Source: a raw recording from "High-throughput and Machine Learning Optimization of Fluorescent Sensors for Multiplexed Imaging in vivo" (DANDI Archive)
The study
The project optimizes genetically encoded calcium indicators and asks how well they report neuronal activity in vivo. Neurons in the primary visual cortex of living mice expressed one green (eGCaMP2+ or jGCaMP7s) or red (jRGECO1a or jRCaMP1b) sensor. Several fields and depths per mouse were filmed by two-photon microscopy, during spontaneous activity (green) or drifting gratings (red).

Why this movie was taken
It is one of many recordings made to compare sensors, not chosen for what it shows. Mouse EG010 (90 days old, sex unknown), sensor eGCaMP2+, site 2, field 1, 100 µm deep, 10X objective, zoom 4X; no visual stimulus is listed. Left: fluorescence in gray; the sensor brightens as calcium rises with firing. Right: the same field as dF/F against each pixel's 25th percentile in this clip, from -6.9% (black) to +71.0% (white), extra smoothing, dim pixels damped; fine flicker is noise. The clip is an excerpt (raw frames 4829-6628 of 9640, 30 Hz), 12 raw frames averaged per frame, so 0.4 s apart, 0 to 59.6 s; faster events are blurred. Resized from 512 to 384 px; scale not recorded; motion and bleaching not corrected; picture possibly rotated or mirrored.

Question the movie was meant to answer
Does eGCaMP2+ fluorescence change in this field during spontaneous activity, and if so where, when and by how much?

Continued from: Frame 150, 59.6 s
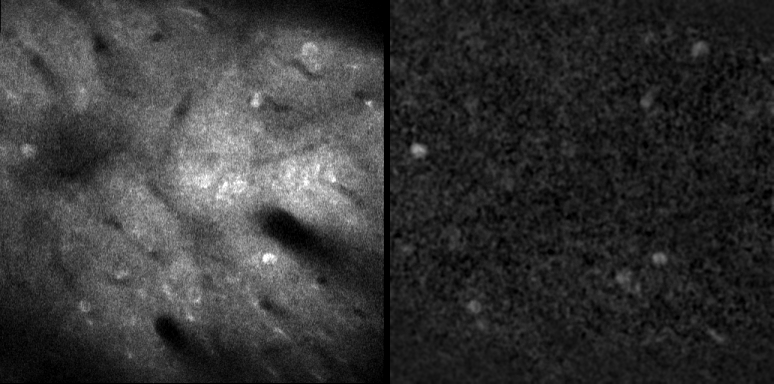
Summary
Neurons in superficial visual cortex fire without a listed stimulus; calcium entry with spikes and synaptic drive brightens eGCaMP2+, and clearance dims it. Two patterns mix. In the first, single somata or small groups fire against a quiet neuropil, as at 4.0-4.8, 14.4, 26.4, 35.6, 42.8 and 55.6 s. In the second, neuropil rises by about 7-11% dF/F across much of the field with some somata, as at 0.4, 6.8, 16.0-16.4, 20.0, 21.6-22.4, 33.2, 41.2, 44.4, 45.6-46.4, 49.2-49.6 and 57.6-58.8 s, probably through shared synaptic drive. Cells peak at different steps within these events, and a few outlast them, as at 17.2 s. Lulls separate the activity, notably around 18.4, 24.8, 30.0, 37.2-39.2, 42.4, 48.4 and 53 s. Most somatic signals fall below half their peak within about 0.4-0.8 s, but some last about 2 s. Lower ring-shaped cells keep their outlines through the broad rises and the tissue moves by only a fraction of a pixel, so focus loss does not explain them. Slight shifts do accompany changes in the balance between upper and lower neuropil, so regional weighting, as at 28.0 and 57.6 s, is less certain.

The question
Yes for somata, and also for neuropil but more weakly. Individual somata rise from baseline to at least 71% dF/F, where the display saturates, so true peaks are unknown. Compact, cell-shaped signals that also brighten in raw fluorescence are the best evidence: 4.0, 8.0, 16.0-16.4, 20.0, 22.0, 26.4, 30.8, 33.2, 35.6, 41.2, 44.4, 49.6 and 58.8 s. They are scattered through the field, while 38.8 s shows the quiet state. Neuropil changes are broader and peak near 11% over the field, clearest at 16.0, 41.2 and 49.2 s; 49.2 s reaches about 16% in the upper tissue. A small axial movement cannot be fully excluded. The movie cannot convert brightness into spikes, give kinetics faster than 0.4 s, or rank this sensor against others.

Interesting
First, neuropil events recur irregularly, and different somata dominate most of them, although one upper soma returns at 44.4, 46.4, 49.6 and 58.0 s. Shared input may recruit changing subsets of neurons, perhaps with arousal state. In mouse visual cortex, stimulus-independent neuropil fluctuations are coherent over at least 200 µm, far more than those between cells, and depend on brain state (PMC5519560), which fits. I am moderately confident in the events, less in the cause. Motion-corrected recordings with pupil, locomotion and LFP measurements, plus a calcium-insensitive marker, could test this.

Second, signal durations differ between cells: one soma was a dim ring 0.4 s after its peak (8.4 s), while others stayed detectable for about 2 s (16.0-18.0 and 21.2-23.2 s). Sustained spiking, calcium buffering or cell type could explain this. The difference is fairly clear, its cause unknown. Cell-attached recording during imaging, with cell-type labels, would separate these.

Third, the persistently bright cell below the larger trunk has a high resting signal yet still responds: it gains about 45% at 46.0 s, fades through 47.2 s, is back at rest by 48.4 s and gains as much again at 58.8 s. Because it returns to rest, prolonged spiking during shared events is likelier than lasting damage, but sensor in the nucleus or unusual expression could explain its brightness. My confidence is moderate for the transients and low for the cause; a structural label and repeat sessions would help.

